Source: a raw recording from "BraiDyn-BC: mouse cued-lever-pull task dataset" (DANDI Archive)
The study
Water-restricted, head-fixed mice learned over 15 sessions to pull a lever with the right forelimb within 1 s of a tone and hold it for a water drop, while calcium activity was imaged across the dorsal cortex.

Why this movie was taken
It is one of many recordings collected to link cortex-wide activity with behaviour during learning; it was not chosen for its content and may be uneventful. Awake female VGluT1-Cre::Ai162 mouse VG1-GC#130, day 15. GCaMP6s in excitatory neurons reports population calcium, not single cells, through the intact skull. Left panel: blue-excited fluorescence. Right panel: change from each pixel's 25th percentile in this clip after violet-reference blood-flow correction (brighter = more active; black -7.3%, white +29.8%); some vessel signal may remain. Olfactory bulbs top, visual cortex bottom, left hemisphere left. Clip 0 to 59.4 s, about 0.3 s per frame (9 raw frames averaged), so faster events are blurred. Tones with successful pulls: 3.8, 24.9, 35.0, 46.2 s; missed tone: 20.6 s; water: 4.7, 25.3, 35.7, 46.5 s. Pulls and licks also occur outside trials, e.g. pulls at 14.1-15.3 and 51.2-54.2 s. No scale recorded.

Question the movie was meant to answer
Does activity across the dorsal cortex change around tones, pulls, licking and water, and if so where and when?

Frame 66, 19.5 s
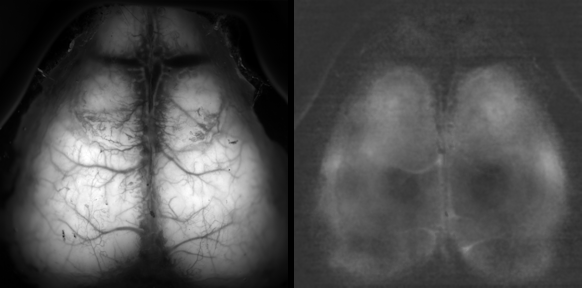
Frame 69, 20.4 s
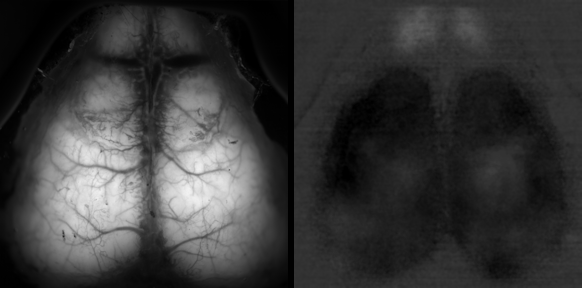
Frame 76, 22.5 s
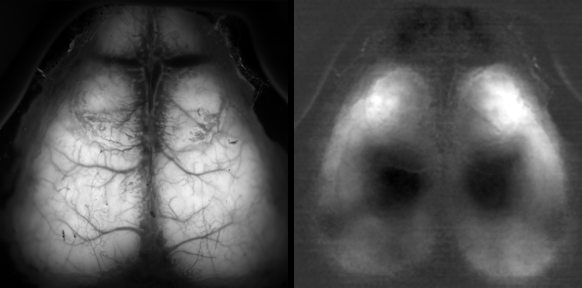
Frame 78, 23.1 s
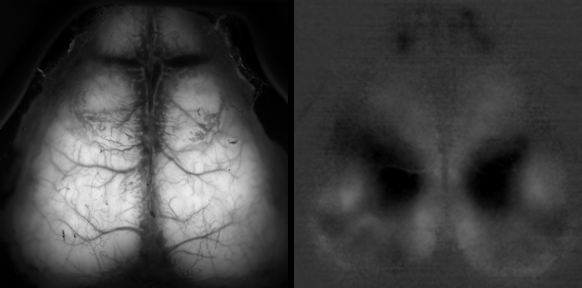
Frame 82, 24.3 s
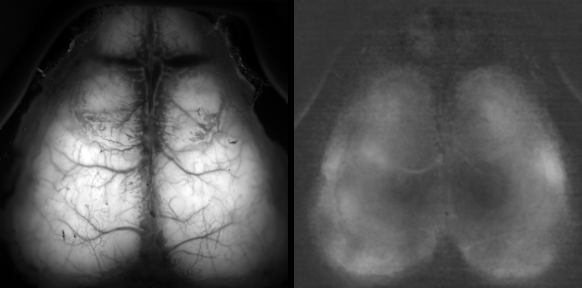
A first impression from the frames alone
Second synchronous burst with no recorded lick or pull and low body movement. Frames: at 22.5 s paired anterolateral frontal and lateral foci flare on both sides, and by 23.1 s frontal signal is only slightly above reference. Notes: no lick or pull is logged, body movement is among the lowest of the clip, and the unprocessed fluorescence rises by about 20%. This is the one large activation without a recorded movement, so it separates internal generation from movement command better than the first burst. Inference: an abnormal discharge, an unrecorded jaw, tongue or whisker movement, or an aborted late response to the missed tone 1.9 s earlier.

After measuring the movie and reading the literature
Brief frontal burst without logged lick or pull
A very large flash of activity lasting about half a second lit both frontal sides of a quiet mouse's cortex with no lick or lever pull recorded; four similar flashes in the same mouse came at or just before an action, so it could be an abnormal discharge of a kind known from some calcium-indicator mice or a mouth or paw movement that the sensors missed.

The tests that would decide cause, face video at 22.2-22.8 s, the 30 Hz data and electrophysiology, were not available, so what follows establishes an event and not its cause.

At 22.5 s, in a quiet interval 1.9 s after a missed tone, both anterolateral frontal areas and a lateral strip flare together. The frontal signal goes from about 1% to 22% (left) and 27% (right) in one 0.3 s frame, falls by more than half in the next, and is near baseline at 23.1 s. Raw blue fluorescence does the same, the image does not shift, and hindlimb and visual cortex hardly change. Averaging nine raw frames can broaden and lower a peak but not create one; it does hide the true width and the order against movement. A one-minute excerpt and a clip-wise baseline cannot make the step, but they make rates unreliable. No lick or pull is logged between 19.5 and 23.8 s.

The event is one of five with similar maps in two clips of this mouse: two here (day 15, including 18.9 s) and three on day 2. In those clips, 19 other action onsets after rest gave steps of 8% or less, against 15-30% for bursts. That, with brevity and bilateral anterolateral location, resembles the interictal-like events published for other GCaMP6 lines.

Several results count against that reading. Four of five bursts sit at or within 0.6 s before a lick or pull onset, more than chance (p=0.02, post hoc); only the present one does not. On day 7 the same mouse shows an intermediate 13% step with the same map (r=0.94) just before a rewarded pull. A lick-related peak in another mouse is almost as brief (0.70 s). The rate is below the published >0.1 Hz. Quiet state alone does not predict bursts (2 of 30 low-state bins per clip). A second mouse shows only weaker, partly matching bursts, and two show none.

I therefore leave discharge and unlogged movement level, at about 43% each. The first reader's point that a missing movement favours internal generation is weak, since the lick sensor needs contact and the body value is a 2 s mean.

The interest lies in the source paper's statement that its animals showed no aberrant short, large calcium activity. Its supporting figure was not available. In one of four mice examined, five bursts have the published appearance; that is a reason to check, not a contradiction proved. A prominence-against-width plot at 30 Hz over this mouse's task and resting sessions, with jaw and paw tracking, would settle it.

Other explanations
(1) Strong premotor or motor burst for a mouth, tongue or paw movement that missed the sensors; about 43%, effectively level. For: 4 of 5 bursts at action onsets; the day-7 step before a rewarded pull has the same map, r=0.94; ALM fires before spontaneous licks; the lick sensor needs spout contact. Against: 19 of 19 non-burst action onsets after rest in the two clips were at or below 7.8%; body sensor 0.2 as a 2 s mean. (2) A discharge that itself causes a twitch: would join both lines, cannot be tested here; counted in the best explanation. (3) Late response to the missed tone at 20.6 s; about 4%: delay of 1.9 s, and 4 of 4 other bursts in this mouse have no tone within several seconds before, except none was individually tested against the full session. (4) Drowsy-state wave or micro-arousal; about 9%. For: hindlimb S1 at the 0-15th percentile before 5 of 5 bursts. Against: only 2 of 30 low-state bins in each clip led into a burst, frontal signal before was only at the 11-37th percentile, and olfactory bulb was not low in one (53rd); no pupil data. (5) Artefact; about 1%.

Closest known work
PMC5604087 (opened; Steinmetz 2017), nearest. Same: large (>10% dF/F), brief, nearly always bilateral, anterolateral widefield events. Differs: mainly Emx1-Cre;Ai93, LFP-confirmed, >0.1 Hz; Ai162 not in its table. Left as new: candidate events of that form in one VGluT1-Cre::Ai162 mouse, unconfirmed. PMC12307678 (opened; source): says such activity was not seen. PMC10255067 (opened): unit firing in ALM before spontaneous licks, mouth movement starting about 62 ms before sensor contact; supports the movement rival; no widefield bursts. PMC8285666 (not opened): widefield cue-to-lick transformation. PMC5550430 (not opened): drug-induced interictal events in V1. PMC6086366 (tried; not in the open collection): meant to be the paper describing Ai162, by memory of its id, so Ai162-specific reports may exist.

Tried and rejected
Light flash, image shift, duplicate frames and blood-flow-correction artefact: rejected. Ordinary action onset after rest: 19 onsets in the two clips gave 1.9-7.8%, so ordinary size is rejected, movement is not. My first claim of a clean gap between bursts and lick onsets: withdrawn in part; it holds for two clips, but day 7 supplies a 13.2% intermediate. Claim that brief width separates bursts from licking: withdrawn (GC#73 f108, 0.70 s). Independence from movement: not upheld for the class. GC#78 as a clean repeat: not upheld; six template steps of 0.36-0.65 amplitude, some inside pull bouts (15.0, 12.9 s), with separate frontal and lateral foci, and its largest one (42.6 s) missed the template. Ai162 epileptiform searches found none. Maps were compared across sessions without registration.

